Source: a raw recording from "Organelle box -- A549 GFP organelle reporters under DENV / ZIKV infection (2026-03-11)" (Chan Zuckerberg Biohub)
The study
Live A549 human lung adenocarcinoma cells, each well carrying one of six GFP-tagged organelle markers, were imaged in 3D every 6 h on a spinning-disk confocal, uninfected or infected with Dengue or Zika virus.

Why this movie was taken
It is one field of an uninfected control well (A6), a reference for infected wells with the same marker. For this marker there are 17 uninfected fields (wells A6, B6), 9 Dengue (C6) and 9 Zika (D6); fields of one well may overlap and are not independent replicates. Left: GFP-tagged GOLGA2, a Golgi apparatus marker, as a maximum projection that may not span the cells' whole depth, reduced in size, gamma 0.7; the brightest parts can saturate. Right: label-free phase of the same field, one plane. Four frames, at 0, 6, 12 and 18 h after the first; filming began a few hours after virus was added to the infected wells. 0.353 µm per pixel. Contrast is fixed; bleaching, drift and focus are uncorrected. Cells can move, divide or detach unseen between frames. The field was not chosen for what it shows and may be uneventful.

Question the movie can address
How do the distribution and brightness of the Golgi reporter, and the cells' shape and number, compare across 18 h without virus?

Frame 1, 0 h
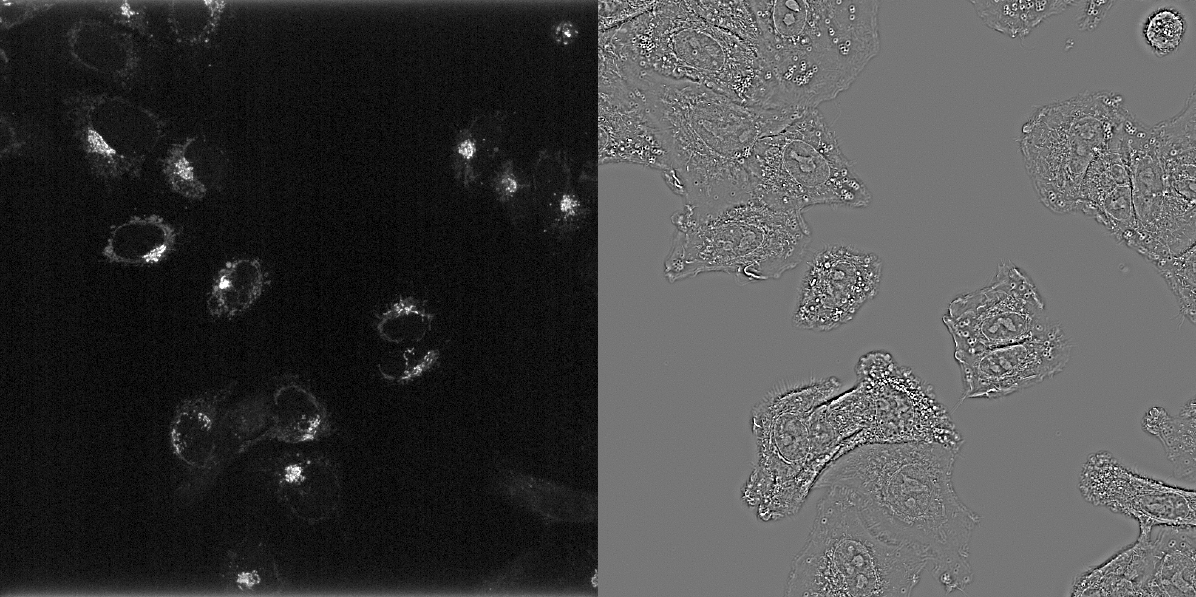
These A549 cells, an epithelial line from a human lung tumour, carry GFP-tagged GOLGA2 (GM130), a matrix protein on the cytosolic face of the cis-Golgi. From other work, GOLGA2 helps tether vesicles arriving from the ER and link Golgi stacks into a ribbon, while dynein pulls Golgi membranes along microtubules toward the centrosome, beside the nucleus. Mitosis normally takes this ribbon apart, and daughter cells rebuild it. Flaviviruses such as Dengue and Zika mature through the secretory pathway, so this uninfected field shows how much Golgi shape and reporter level vary without virus.

At the start, most cells are in an interphase-like state, spread flat in small adherent islands with open substrate between them. Many gather GOLGA2 into one compact cluster on one side of the nucleus; others hold it as an arc or separate puncta along the nuclear edge, so Golgi organisation already differs between neighbours. Several cells also show a fainter nuclear rim and surrounding meshwork, possibly reporter in the nuclear envelope and ER, though autofluorescence could contribute. Brightness varies widely, probably reflecting unequal expression, with some cells nearly dark. One cell has rounded up and contains punctate GOLGA2; it may be mitotic, loosely attached or dying, which one frame cannot decide.

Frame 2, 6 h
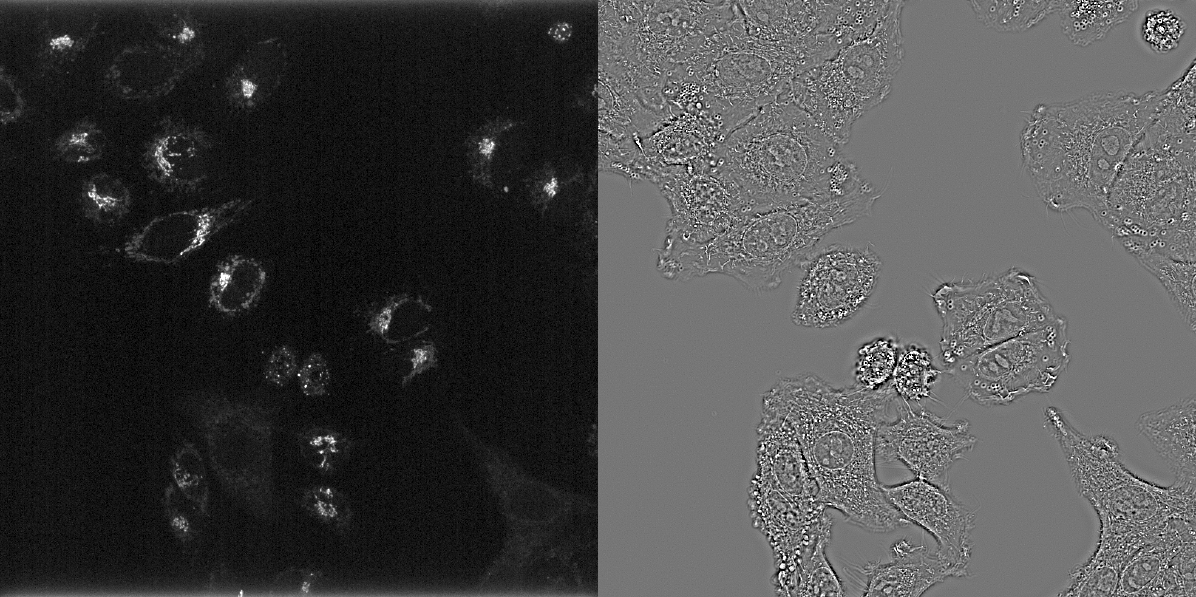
Three Golgi-bright cells of the lower island have probably divided, sharing their reporter between daughters at different stages of the mitotic cycle. The clearest case is a pair of rounded, touching cells at the island's edge, where a spread cell with a one-sided Golgi stood at 0 h. Both hold scattered GOLGA2 puncta over a dim haze, which fits late mitosis or cytokinesis: in other cells, CDK1 phosphorylates GOLGA2, importin-α then competes off the tether p115 (PMC6754406), and the Golgi vesiculates and is shared between daughters. Just below, two small spread neighbours each carry a branched or clustered Golgi where one large cell lay, probably daughters already rebuilding theirs. A third pair of small cells, with faint Golgi, lies on the island's far side where one cell held a beaded arc. Each pair together carries about 0.7 to 1.1 times the reporter of the cell it replaced, as expected if that cell's Golgi was partitioned, though 6 h gaps hide the lineage.

The lone interphase cell keeps its compact Golgi, while the two-cell island's Golgi has shifted around the nuclei. The isolated round cell remains round and punctate, making ordinary mitosis unlikely; arrest, poor attachment or death remain possible.

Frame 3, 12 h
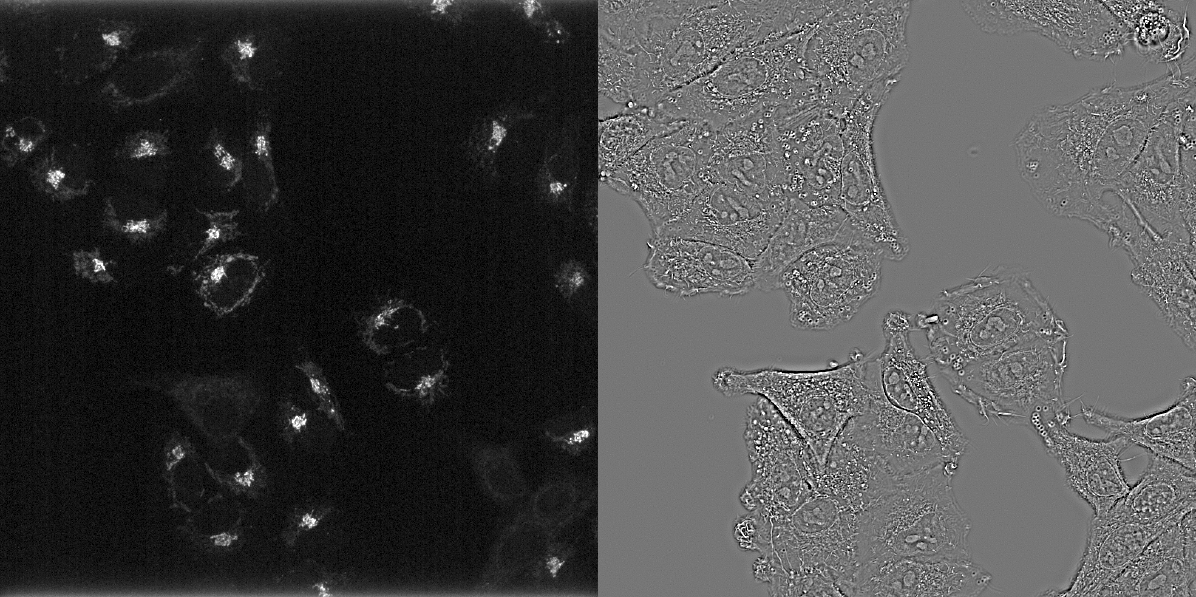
The rounded pair has most likely completed division and rebuilt its Golgi. No cell of the lower island is rounded now, and all six bright cells fully in view there gather GOLGA2 beside the nucleus instead of in scattered puncta. An elongated cell stands where the pair was and is probably one daughter. Its close neighbour may be the sister, but could equally be the small spread cell that lay just below at 6 h, so the second daughter is not identified. Once CDK1 activity falls, GOLGA2 is dephosphorylated and tethers again, and dynein gathers the fused membranes at the centrosome; 6 h sampling gives only the endpoint.

The upper island now holds about eleven distinct Golgi clusters, up from about eight. Smaller cells occupy the region where a stretched cell had a broad Golgi arc, so division is likely, though migration from outside the field may contribute. Clusters there are tighter, with a median length near 6 µm against 10 µm at 6 h. That fits more cells in early interphase, since in another human line the compact Golgi is typical of G1 (PMC7290758), though focus could contribute.

The formerly lone cell now touches that island but keeps its compact Golgi and fainter perinuclear meshwork, while the nearly dark cell stays dark. The suspect round cell remains round against a spread neighbour, so its fate is unresolved.

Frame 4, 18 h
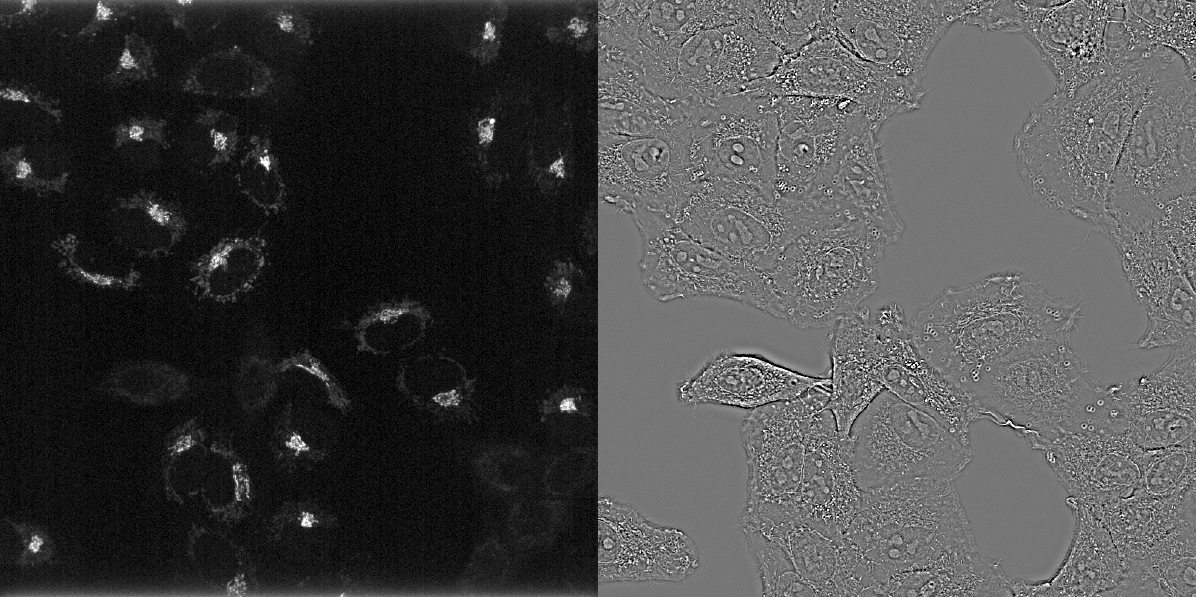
The nearly dark cell has probably divided: where it stretched across the lower island's upper edge, there are now two smaller cells, one spindle-shaped and one against the island, joined by a thin process, both with the same faint haze and no clear Golgi cluster. Their reporter level matches that of the single cell at 12 h. Sister cells sharing low levels fits inherited weak expression, although an unseen migrant is possible.

A few bright cells have stretched GOLGA2 along the nucleus. At the upper island's lower corner an arc about 13 µm long replaces a 5 µm cluster, probably in the same cell, and one lower-island Golgi lengthens from about 7 to 14 µm. The elongated cell's Golgi bends into a band without lengthening. In the formerly lone cell and both cells of the two-cell island, the bright Golgi covers more area while the cell's total reporter stays about steady, so the same protein is probably spread wider. In another human line the ribbon extends along the nucleus in S and G2 (PMC7290758); cell flattening or focus could also do this. Most Golgi remain compact and the median length is unchanged since 12 h, so this is a change in some cells, and it needs no virus.

The islands are joining as cells spread and move, and another cell has entered the field. The suspect round cell is no longer recognisable; it may have spread, detached or left.

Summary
These uninfected A549 cells kept a working interphase Golgi while growing. GOLGA2 helps capture arriving vesicles and link cis-Golgi stacks, and dynein gathers them beside the nucleus. At 0 h most bright cells held a one-sided cluster, arc or group of puncta. By 6 h three bright cells of the lower island had probably divided. One rounded, touching pair had scattered puncta and haze, as expected if mitosis had dismantled the Golgi, and each pair together carried roughly the reporter of the cell it replaced. By 12 h no cell of that island was rounded and its bright cells had juxtanuclear clusters, so Golgi reassembly after division is likely, though the steps and the exact sisters fell between frames. Tight clusters were common at 12 h and stayed so at 18 h, while a few Golgi stretched into longer arcs, which could reflect ribbon extension, cell flattening or focus. The islands enlarged and began to join through probable divisions, spreading and immigration. The lone cell joined the upper island without visibly dividing. The isolated round cell persisted to 12 h, and its fate is unknown.

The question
The movie answers this partly. GOLGA2 stayed mainly juxtanuclear in all four frames, but its form varied: mixed at 0 h, dispersed in the rounded pair at 6 h, and mostly compact at 12 and 18 h with a few extended arcs. Median Golgi length was about 8 µm at 0 and 6 h and 7 µm at 12 and 18 h. The field's total reporter rose by about a third, but this follows the number of Golgi: peak level per Golgi changed by about a tenth, and three cells that did not visibly divide kept their totals within about 20%, so bleaching was small. Few areas saturate; focus still limits exact comparison. Cells mostly remained spread, with transient rounding in the probable mitosis, and cell cover grew from about 48% to 72% of the field. Distinct Golgi clusters rose from roughly 17 to 27 between 0 and 18 h, but dim cells and immigration make this an imperfect cell count. One field cannot define the normal range or show a viral effect.

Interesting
1. Bright cells, including the lone cell at all four times, show reporter around the nucleus beyond the main cluster. Overexpressed GOLGA2 may occupy ER-associated membranes, or small Golgi elements may lie there. The pattern is clear, its identity uncertain. Co-imaging ER and trans-Golgi markers, plus untagged cells for autofluorescence, would separate these.

2. Nearly dark cells lie close together, at lower right in all four frames, and the lower island's dim cell is probably replaced by two equally dim cells. In another uninfected well an isolated dim cell is likewise replaced by two dim cells. Low expression may be inherited, through silencing or a lost tag. Confidence is moderate for persistence and lower for lineage. Frequent imaging with a nuclear label, then sorting, endogenous GOLGA2 staining and genotyping, would test it.

3. The lone cell and both cells of the two-cell island remain apparently undivided, and by 18 h their bright Golgi covers about 1.4 to 2 times its 0 h area with little change in total reporter. The ribbon may extend along the nucleus late in interphase, as in RPE1 cells (PMC7290758), or the cells may simply flatten; confidence is low. A FUCCI reporter with 10-minute volumetric imaging could relate Golgi extent to cell-cycle stage and spread area.

